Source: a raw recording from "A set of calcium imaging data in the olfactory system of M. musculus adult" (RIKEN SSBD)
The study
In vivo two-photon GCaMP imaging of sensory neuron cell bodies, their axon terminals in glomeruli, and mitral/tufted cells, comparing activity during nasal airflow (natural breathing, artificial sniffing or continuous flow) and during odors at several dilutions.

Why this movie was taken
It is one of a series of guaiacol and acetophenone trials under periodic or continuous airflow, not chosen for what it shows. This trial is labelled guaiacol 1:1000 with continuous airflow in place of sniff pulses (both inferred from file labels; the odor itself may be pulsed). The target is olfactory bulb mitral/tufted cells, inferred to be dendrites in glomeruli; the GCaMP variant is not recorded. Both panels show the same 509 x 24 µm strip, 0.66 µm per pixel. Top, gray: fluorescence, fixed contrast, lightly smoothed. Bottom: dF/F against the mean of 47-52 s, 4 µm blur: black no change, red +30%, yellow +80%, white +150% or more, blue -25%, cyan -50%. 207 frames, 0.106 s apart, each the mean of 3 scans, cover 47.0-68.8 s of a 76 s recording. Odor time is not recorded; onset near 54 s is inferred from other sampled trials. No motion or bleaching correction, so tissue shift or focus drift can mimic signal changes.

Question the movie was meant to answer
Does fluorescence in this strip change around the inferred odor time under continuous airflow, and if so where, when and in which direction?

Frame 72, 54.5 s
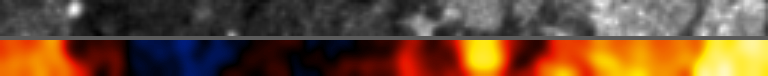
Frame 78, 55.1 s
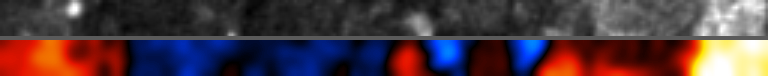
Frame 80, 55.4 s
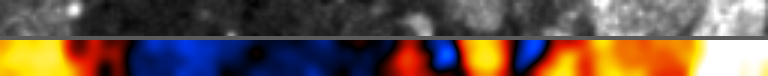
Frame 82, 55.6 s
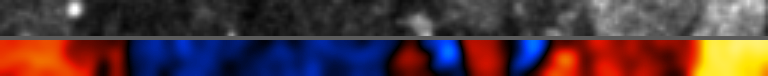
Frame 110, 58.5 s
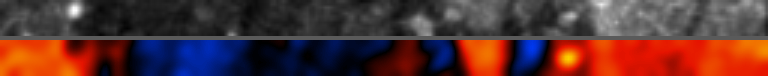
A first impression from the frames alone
Ten evenly spaced 0.6 s bursts in a trial labelled continuous airflow, appearing only during the odor response. Seen: excited glomeruli burst about every 0.6 s from 54.6 to 60.1 s, with no such rhythm before or after. From my notes: repeat guaiacol trials burst within about 0.1 s of the same times, and the interval equals the artificial-sniff period. Inference: odor delivery or suction probably still pulses although the mechanical airflow does not. An intrinsic bulb oscillator reset by the first volley is less likely but not strictly excluded, because it too would be time-locked. If odor alone is pulsed, the trial separates chemical rhythm from mechanical rhythm. If not, the airflow label needs correcting.

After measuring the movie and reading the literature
Bulb bursts follow probable odor pulses, not airflow
In a mouse given steady nasal airflow, several smell-relay areas in the brain burst ten times, about 0.6 seconds apart, only during the odor, most likely because the odor itself came in puffs at the same 0.6-second period used for artificial sniffs.

Untested first: no valve, pressure, breathing or odor-concentration trace exists, so that the odor was pulsed is an inference. The bursts are seen.

Mitral and tufted cells carry smell signals out of the olfactory bulb. They can be driven rhythmically by odor arriving in pulses or by air pushing on the nasal lining. In this trial, labelled steady airflow, 5 of 7 measured regions burst ten times during the odor. At the right edge the interval averages 0.591 s, SD 0.017 s. Before and after odor the same fit finds nothing above 2.2 times background, although it finds the pre-odor rhythm in all seven regions of both periodic-airflow movies. Movement is tiny, no consecutive frames repeat, and one region stays almost unmodulated, so display or excerpting did not produce it. Three-scan averaging and 0.106 s sampling could fold a 7.8 Hz signal to this period, but such a signal would not appear only during odor at up to 118%.

All six movies show ten right-edge bursts, each trial with a fixed small lag. Other regions depend on the odor: the left region gives ten bursts to guaiacol and one or two peaks to acetophenone. This fits an external clock better than breathing or a bulb oscillator.

Does air or odor pulse? No pre-odor rhythm exists in 4 of 4 continuous trials; it exists in 2 of 2 periodic ones. During guaiacol, region G2, driven by periodic air, keeps 8.3% modulation in the periodic trial and 1.7% and 0.7% in the continuous ones. Its deeper suppression would predict 9.0%, so suppression is not the reason. Region G3 first seems to oppose this: its modulation is 10-11% in all three trials. Its phase decides: in the periodic trial it matches the mechanical phase, in both continuous trials it is nearly opposite, in 10 of 10 columns each. The usual mechanical drive was therefore absent during odor in 2 of 2 guaiacol continuous trials. Limits are one guaiacol periodic trial, one strip, and acetophenone G2 data that do not discriminate. A small or inverted valve pressure pulse remains possible.

The record says that the odor may be pulsed. The likely source, Iwata et al. 2017, was not found in the open collection or read. The nearest paper opened shows mouse mitral/tufted cells following odor pulses under nearly constant airflow (PMC9145232); another shows that steady clean air imposes no rhythm in rat (PMC3027679). What is left as new is the side-by-side comparison and the G3 reversal, whose cause is untested.

Verdict: observation confirmed; odor pulsed in steady air about 90% likely; mostly experimental design and known physiology, so interest is low.

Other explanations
1) Airflow or suction turns periodic during odor, or valve switching makes pressure pulses (about 7%): fits the clock and the window. Against: G2 lacks the rhythm and G3 is nearly opposite to the mechanical phase in 2 of 2 guaiacol continuous trials. Not excluded: a small or inverted pressure pulse that G2 does not sense, and all of this is without a pressure trace. 2) Intrinsic bulb oscillator reset by the first volley (about 1-2%): against, same period as imposed airflow (0.596-0.606 s in 104 before odor), lag SD of at most 0.017 s, abrupt stop after ten cycles with two odors (16, 20), and the left region after a strong first acetophenone volley gives 1 peak in both continuous trials (25). 3) The animal's own breathing (about 1%): right-edge burst times agree within 0.13 s of trial 102 in all 5 other trials (20); no rhythm outside odor. 4) Motion, flicker, splicing, or aliasing of a 7.8 Hz signal such as heartbeat by the 0.106 s frames (<1%): three-scan averaging leaves 23% of such a signal (25), but it would not stop outside odor, reach 118%, or spare G2.

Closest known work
Nearest: PMC9145232 (opened, passages), Dasgupta 2022. Same: mouse mitral/tufted cells follow odor pulses (2-20 Hz) while a compensating valve keeps airflow nearly constant. Differs: electrophysiology, natural breathing. Left as new relative to it: a side-by-side periodic/continuous comparison in the same glomeruli at 0.6 s, with the G3 phase reversal. PMC3027679 (opened, passages), rats with double cannulation. Same: periodic clean airflow imposes a bulb rhythm, continuous airflow does not. Differs: LFP and units, no pulsed odor in steady flow in the passages read. PMC7378796 (opened, passages): cites Iwata 2017 for sniff-locked calcium signals and phase change with airflow frequency; no continuous-flow odor pulses in the passages read. PMC8127944 (not opened; abstract opening): mitral/tufted activity structured by odor plumes.

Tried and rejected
Fitting at 0.609 s lowered R2 and blurred phase; 0.600 s was used afterwards. Against or neutral to the reading: G3 has the same amplitude in continuous and periodic guaiacol trials (10-11%), resolved only by phase (25). Acetophenone G2 modulation is about 4% in all three trials and does not discriminate (20), perhaps light from active neighbours. G2 suppression differs between conditions (-0.33 against -0.20; 20); scaling for it did not remove the effect (25). A weak 0.6 s shift of at most 0.18 px exists during odor (16). The bright spot carries about 17% rhythm and cannot serve as a stable reference (12). Phases in a check were aligned between trials on the right-edge burst.

